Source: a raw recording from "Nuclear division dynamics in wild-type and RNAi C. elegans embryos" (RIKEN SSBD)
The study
A collection of 3D time-lapse recordings of early C. elegans embryos, either wild type (N2) or with one gene silenced by RNAi, made to measure nuclear division dynamics.

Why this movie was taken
It is one recording of many, and one of several listed for RNAi of taf-9 (T12D8.7); wild-type recordings in the same format serve for comparison. It was not chosen for what it shows and may be uneventful. Imaging is label-free DIC: there is no fluorescent marker, and grey relief reflects optical differences in the specimen. The six panels are six focal planes of the same embryo, 3.5 µm apart, in reading order (top row left to right, then bottom row), so a nucleus can pass from one panel to the next. Scale 0.158 µm per pixel. Anterior is not marked. 180 frames, 40 s apart, cover 0 to 119.3 min; time since fertilisation is not recorded, so time 0 is only the start of recording. Each frame was shrunk and divided by its median brightness, so overall brightness changes between frames are not informative. 10 frames are missing and appear black; they are gaps in this copy, not events.

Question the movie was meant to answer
When and where do nuclei divide in an early embryo after taf-9 RNAi, and does this differ from wild type?

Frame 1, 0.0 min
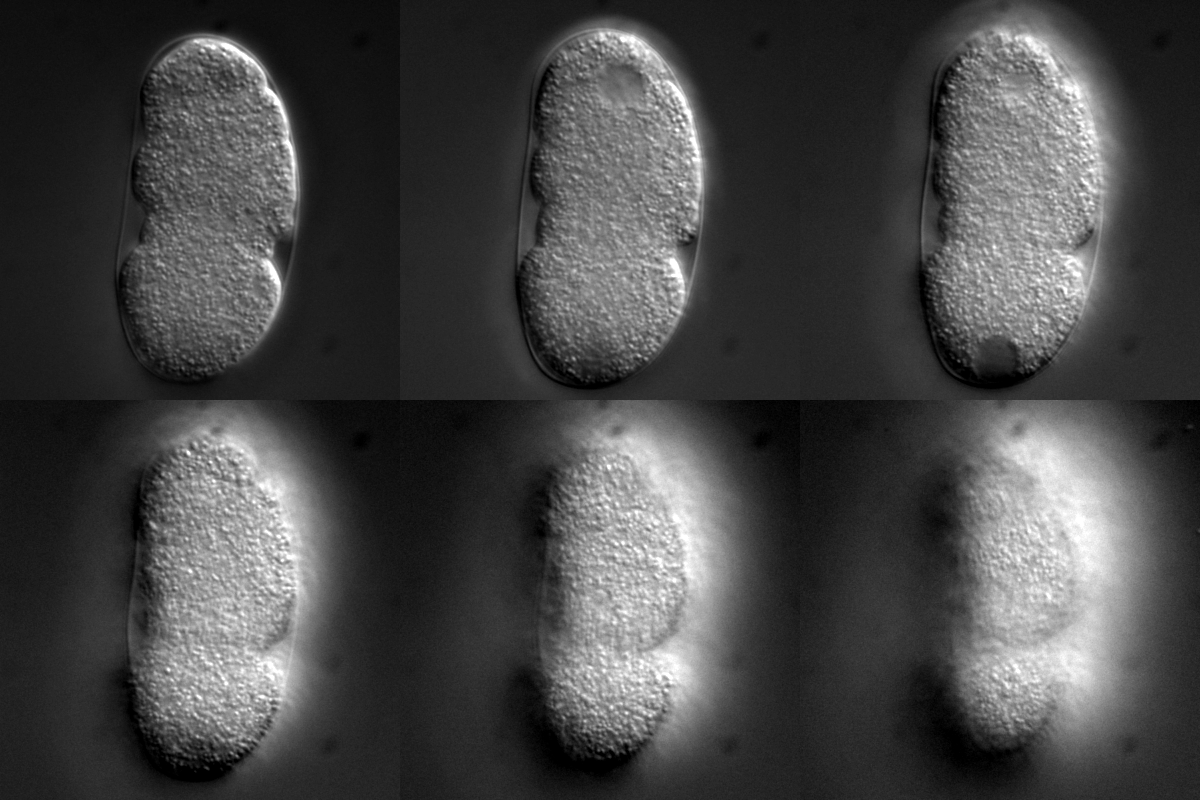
This is a fertilised *C. elegans* egg, still a single cell inside its eggshell, in the pronuclear stage before first mitosis. Yolk granules roughen the cytoplasm and are excluded from nuclei, so the two pronuclei show as smooth discs near opposite poles, one in the second and third planes and the other in the third.

The cortex suggests which end is which. Indentations pucker the flanks of the longer part, while the other end is rounded and smooth beyond a deep constriction that does not cut through the cytoplasm. In wild type, a sperm-derived cue relaxes posterior actomyosin, so contractile ruffling retreats anteriorly and ends at a transient pseudocleavage furrow. By that logic the smooth end is probably posterior and holds the sperm pronucleus, with the oocyte pronucleus at the opposite pole.

Normally the pronuclei then meet in the posterior half, centre and rotate with their centrosomes, and enter an asymmetric division into a larger AB and smaller P1.

TAF-9 is a subunit of the TFIID transcription machinery. Maternal products drive the first cleavages, so its loss would be expected to matter mainly later, once zygotic transcription sets cell-cycle timing and fates. So far, polarity looks established normally.

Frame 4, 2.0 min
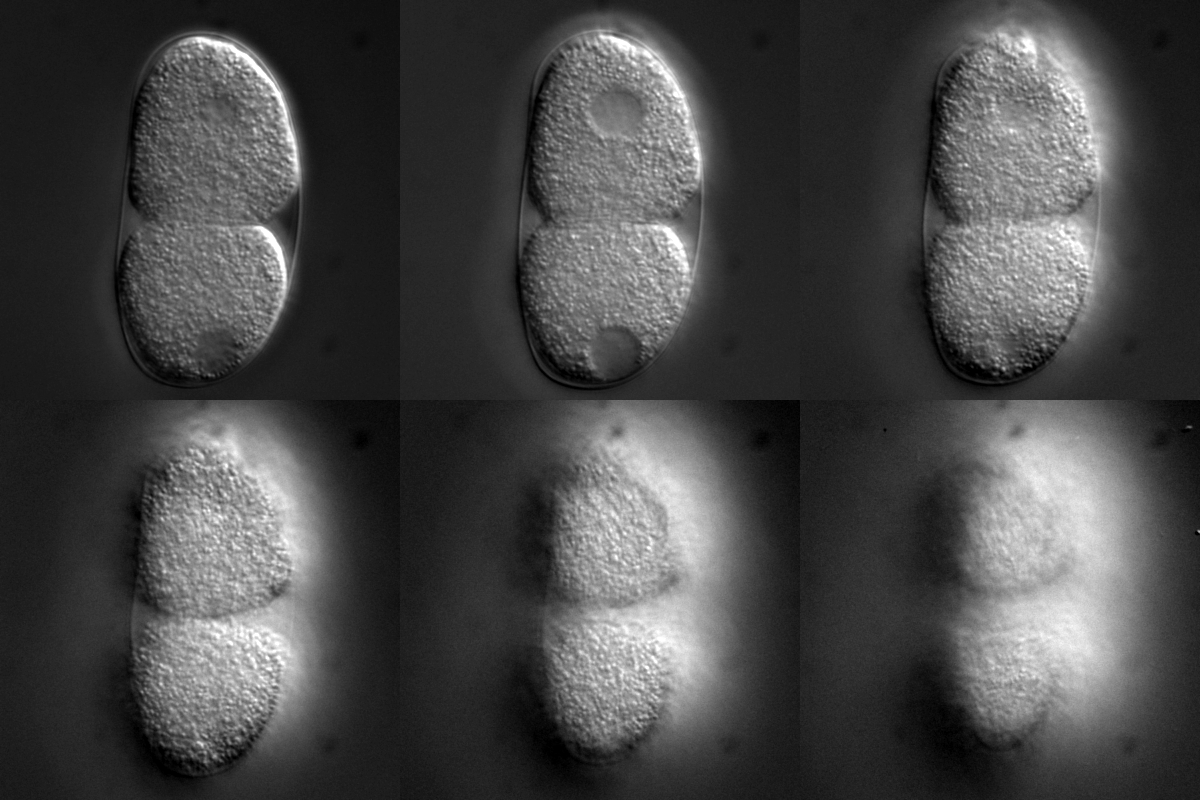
The zygote's contractile cortex is tightening into a deep pseudocleavage furrow while its two pronuclei grow and begin to travel. The constriction sharpens from 0.7 min and by 2.0 min looks like a line across every plane, dividing the cytoplasm into two rounded lobes. On shape alone it could pass for cytokinesis, but the preceding stage argues against that: no spindle-like clearing has crossed the cell, the two smooth discs are still those that began at opposite poles, and the ruffles fade only on the anterior lobe. In wild type, actomyosin flows anteriorly, away from the sperm cue, and this transient furrow forms at the border between the contractile anterior cortex and the relaxed posterior cortex.

The puckers along the anterior lobe smooth out as contraction becomes concentrated at the furrow. The smooth posterior lobe is the side with the relaxed cortex, as expected when PAR polarity is being established.

Both pronuclei enlarge and gain crisp outlines, consistent with chromatin decondensing and nuclear import. The oocyte pronucleus moves about 5 µm inward from the anterior pole, while the sperm pronucleus stays against the posterior cortex, where its centrosomes' asters are probably still short. Polarity and pronuclear growth give no sign of a taf-9 defect.

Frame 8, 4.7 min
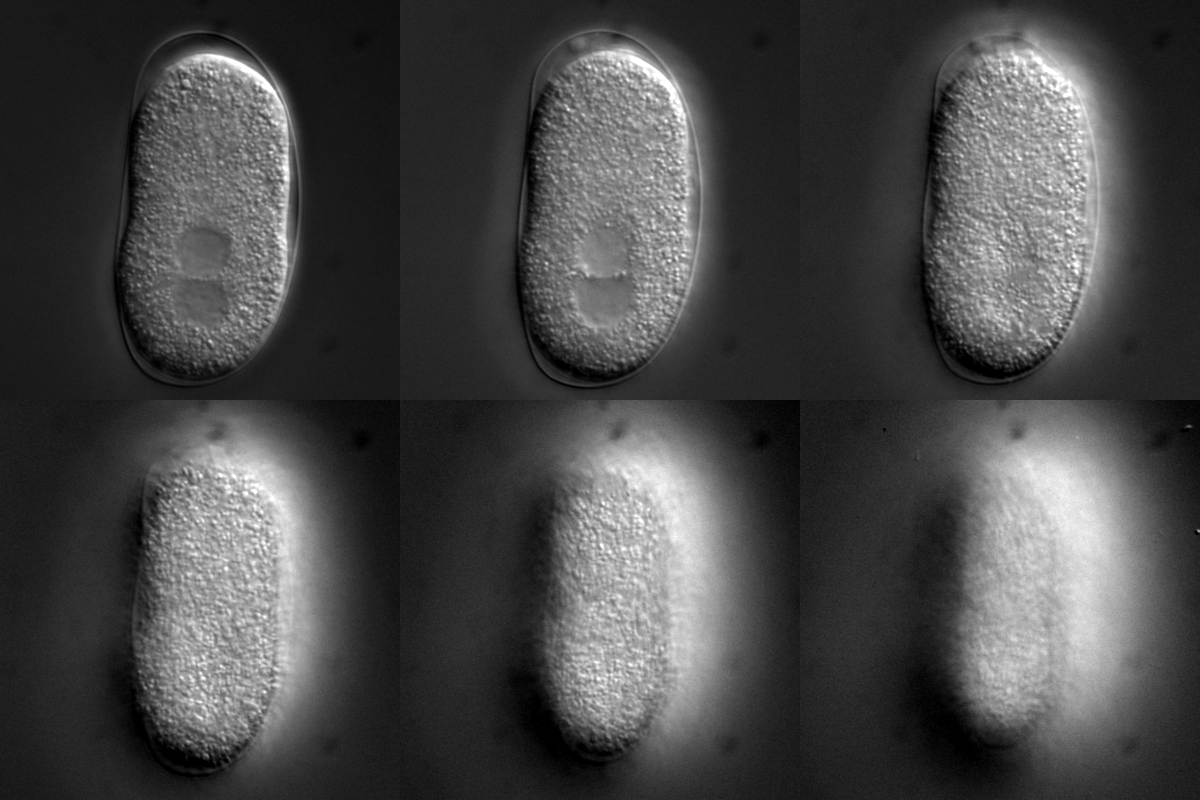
The pronuclei have just met, in a zygote that is still a single cell. The deep pseudocleavage furrow relaxes between 3.3 and 4.7 min and leaves continuous cytoplasm in every plane that can be resolved. Actomyosin contractility is probably subsiding, and the cell settles into a smooth cylinder, pulling back from the shell at its anterior end.

The oocyte pronucleus creeps at first, covering about 9 µm in two minutes, then accelerates through the constriction and travels roughly 13 µm in the last 40 s. The sperm pronucleus leaves the posterior cortex and moves about 9 µm inward over the interval. In wild type, the sperm centrosomes' microtubule asters push that pronucleus off the cortex, while dynein on the oocyte pronucleus walks it toward them; speeding up on approach fits aster capture. They now abut, flattened together, about 70% of the way to the posterior pole, as in wild type. So taf-9 RNAi has not visibly disturbed migration.

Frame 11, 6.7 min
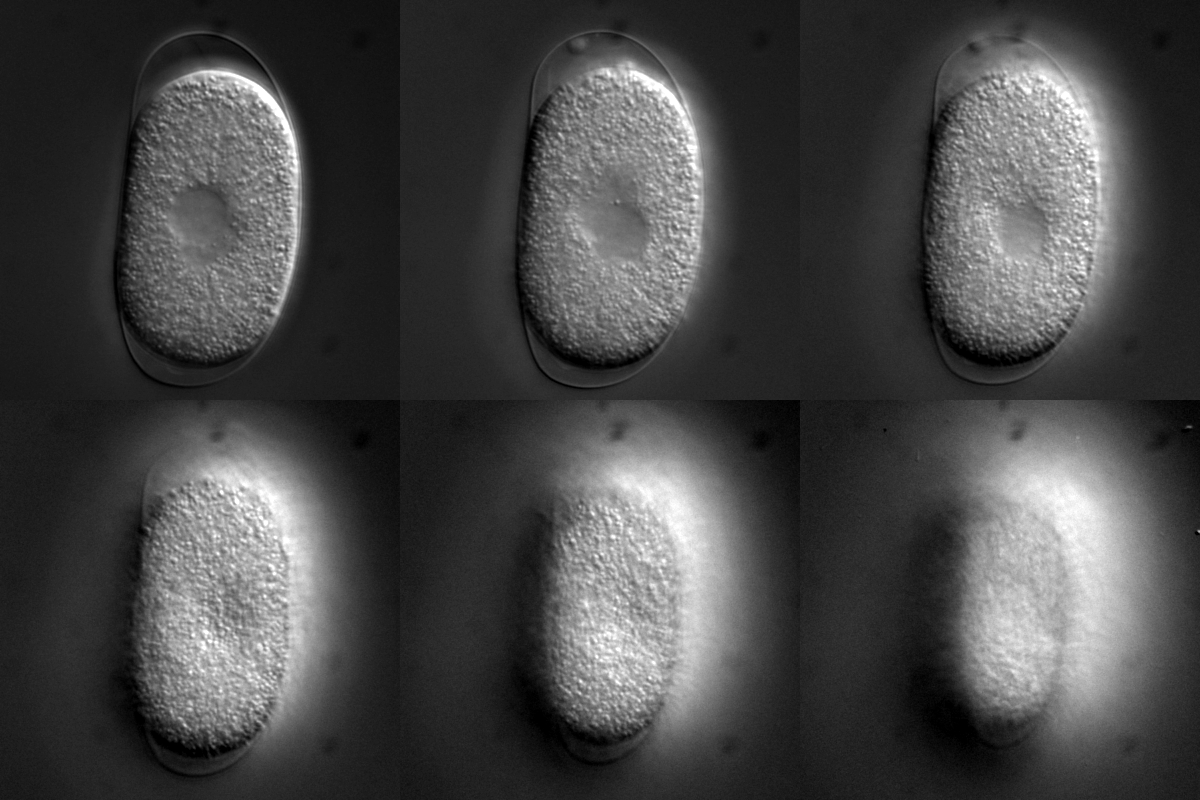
The pronuclear pair is centring and rotating, which prepares the first spindle. Since meeting, the two pronuclei have travelled together about 7-8 µm anteriorly, fastest in the first 80 s and then slowing at mid-cell. In wild type, dynein pulling on the sperm asters' microtubules drives this, and the pull balances out near the centre.

The pair also turns in depth. The oocyte pronucleus stays in the first planes while the sperm pronucleus sinks into the second and third and slides beneath it, until they lie almost stacked; focus drift would have shifted both together. Because centrosomes normally sit at the junction between pronuclei, this turn probably swings their axis toward anterior-posterior, although the centrosomes themselves cannot be resolved.

The zygote meanwhile shortens, broadens against the shell's flanks and leaves gaps at both poles, probably as cortical tension evens out. Both pronuclei still exclude yolk and keep definite outlines, so envelope breakdown is not evident. Centration gives no sign of a taf-9 defect.

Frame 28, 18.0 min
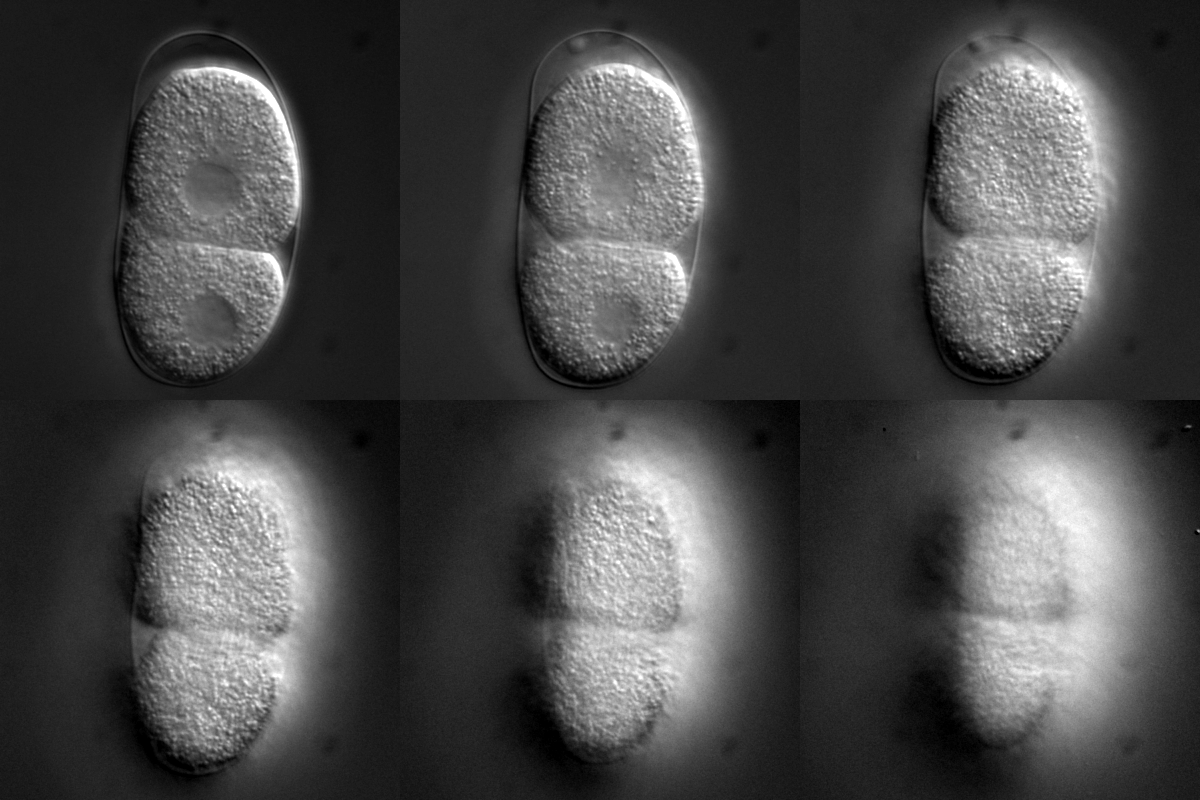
The zygote completes its first mitosis and true cytokinesis, producing a larger AB and smaller P1. By 8.7 min the crisp pronuclei have blurred away, probably because their envelopes broke down and yolk-free spindle cytoplasm mixed with its surroundings. By 10.7 min smooth spindle regions stretch along the long axis and one flank starts to indent, suggesting anaphase, although chromosomes cannot be resolved. The furrow is deep by 12.0 min and a boundary crosses the embryo by 14.0 min. Unlike the pseudocleavage furrow, it persists.

AB takes about 57% of the length, which fits normal PAR-dependent cortical pulling that displaces the spindle posteriorly; P1 now fills the former posterior gap. Re-forming nuclei enlarge and sharpen through 18.0 min, consistent with chromatin decondensation and nuclear import in interphase. The AB nucleus sits toward P1, whereas P1's is near its cell centre. Maternal products normally suffice for this division, and taf-9 RNAi has not visibly disrupted it. AB normally divides first, the next timing to check.

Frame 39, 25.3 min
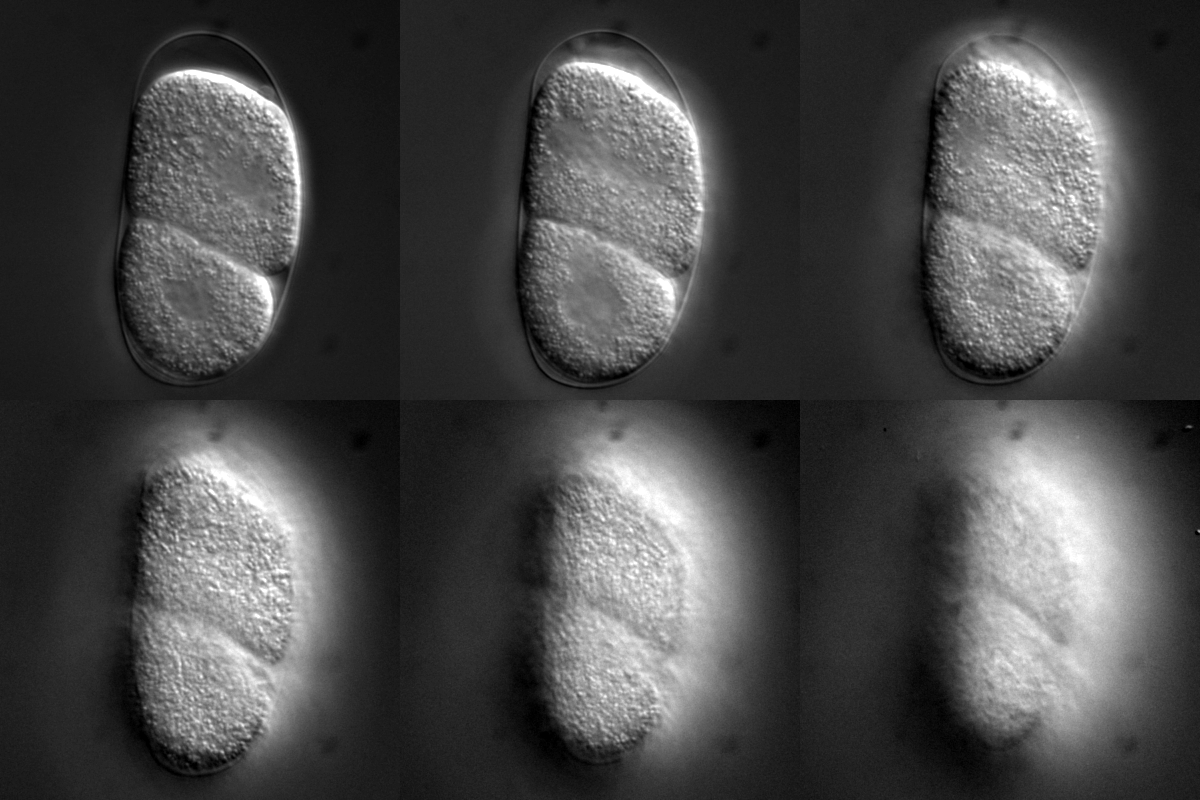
AB has entered mitosis ahead of P1, answering the timing question left at 18.0 min. Both interphase nuclei keep swelling, but AB's crisp outline blurs between 22.7 and 24.0 min, probably as its envelope breaks down, while P1's nucleus is still well defined. By 25.3 min P1's nuclear outline is softening too, so its own breakdown may be starting. In wild type, AB also leads by about two minutes, a lag attributed to PAR-dependent differences in cell-cycle regulators and checkpoint activity.

By 25.3 min AB has lengthened obliquely, with smooth, yolk-free regions toward opposite flanks and in different planes, suggesting a tilted anaphase spindle. No furrow is visible yet. AB now pushes past one side of P1 and tilts their shared boundary; this skew normally begins to set the dorsal-ventral axis.

P1's nucleus has moved toward AB and elongated along the embryo's axis by 22.7 min, consistent with centrosome rotation, though the centrosomes are unresolved. There is no clear taf-9 defect.

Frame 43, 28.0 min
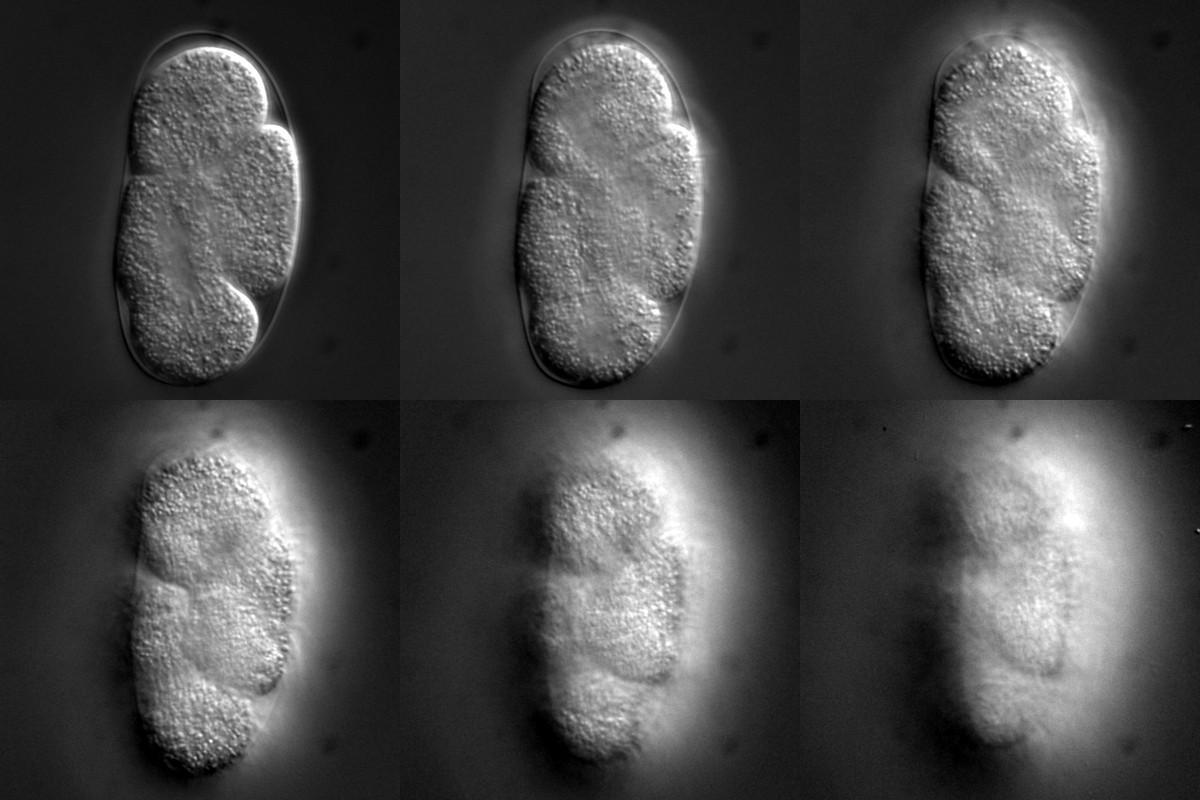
AB is dividing into ABa and ABp, and P1 follows closely, so the embryo is passing from two cells toward four. AB's furrow cuts in from its free anterior flank at 26.0 min and deepens by 26.7; by 27.3 a boundary separates the lobes in the deeper planes, although final closure is not resolved. This supports the earlier tilted-anaphase reading.

As ABp extends posteriorly along one flank, P1 is deformed into a wedge whose front reaches up the opposite side toward ABa. Confinement by the shell probably turns AB's oblique elongation into this skew, which in wild type puts ABp on the future dorsal side.

P1's yolk-free region stretches along its long axis from 26.0 min, then notches appear on its flanks by 28.0, with smooth cytoplasm in the posterior lobe. That suggests anaphase and early cytokinesis toward EMS and a smaller P2, not yet separated. The furrow lag of roughly two minutes resembles wild type, with no evident taf-9 delay.

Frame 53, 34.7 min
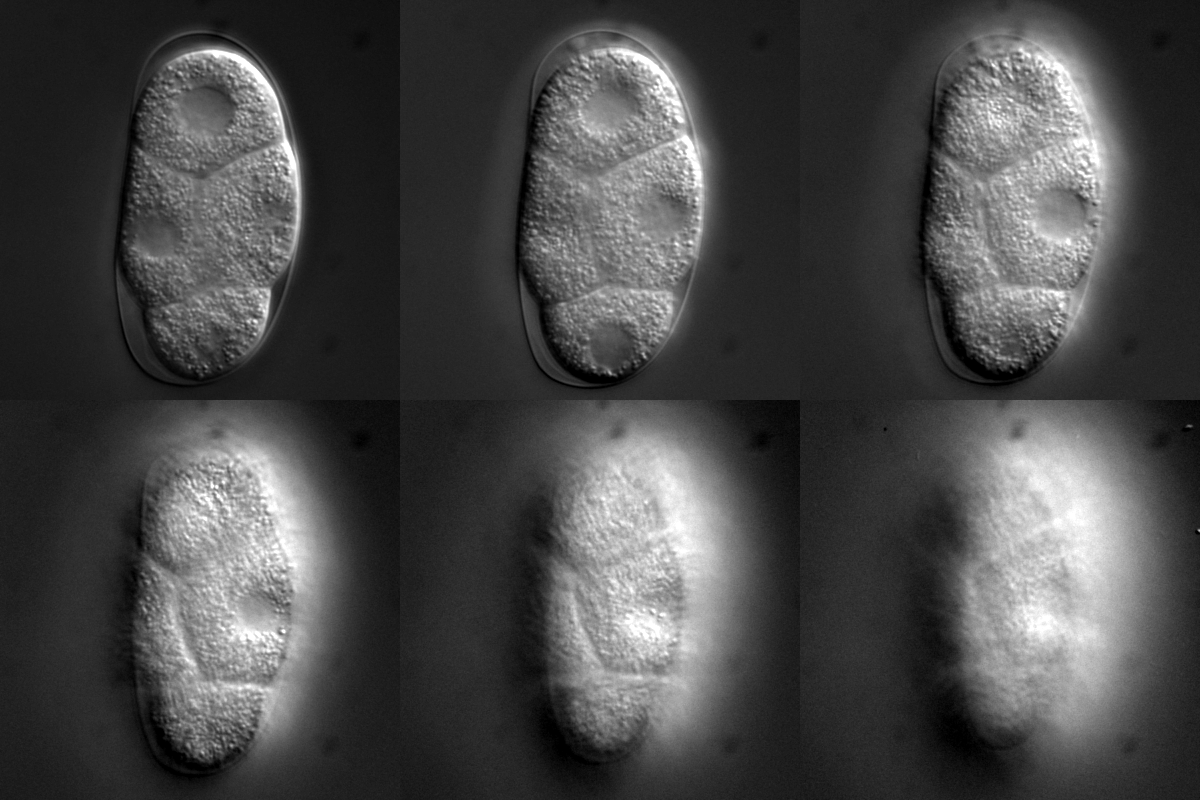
The embryo has reached the four-cell stage, and all four cells have returned to interphase. A boundary separates P2 from EMS by 29.3 min, so P1's cytokinesis followed its furrow closely. Nuclei re-form from about 30 min, then enlarge and sharpen through 34.7; none shows clear envelope breakdown. The EMS nucleus shifts from near P2 toward mid-cell, perhaps as its centrosomes' microtubules reposition it.

The freshly divided cells are rounded, with deep notches between them. By 33-35 min they flatten together into straight interfaces and the notches largely fill, probably because cytokinetic cortical tension falls while adhesion spreads the contacts. ABp lies opposite EMS and meets P2 broadly in the deeper planes, completing the skewed, diamond-like arrangement. In wild type, P2 contact delivers Notch signals to ABp and Wnt signals to EMS; no signalling is visible here.

Zygotic transcription normally begins around now in the somatic cells but is repressed in P2, so taf-9 loss could start to matter. Cell positions so far look normal.

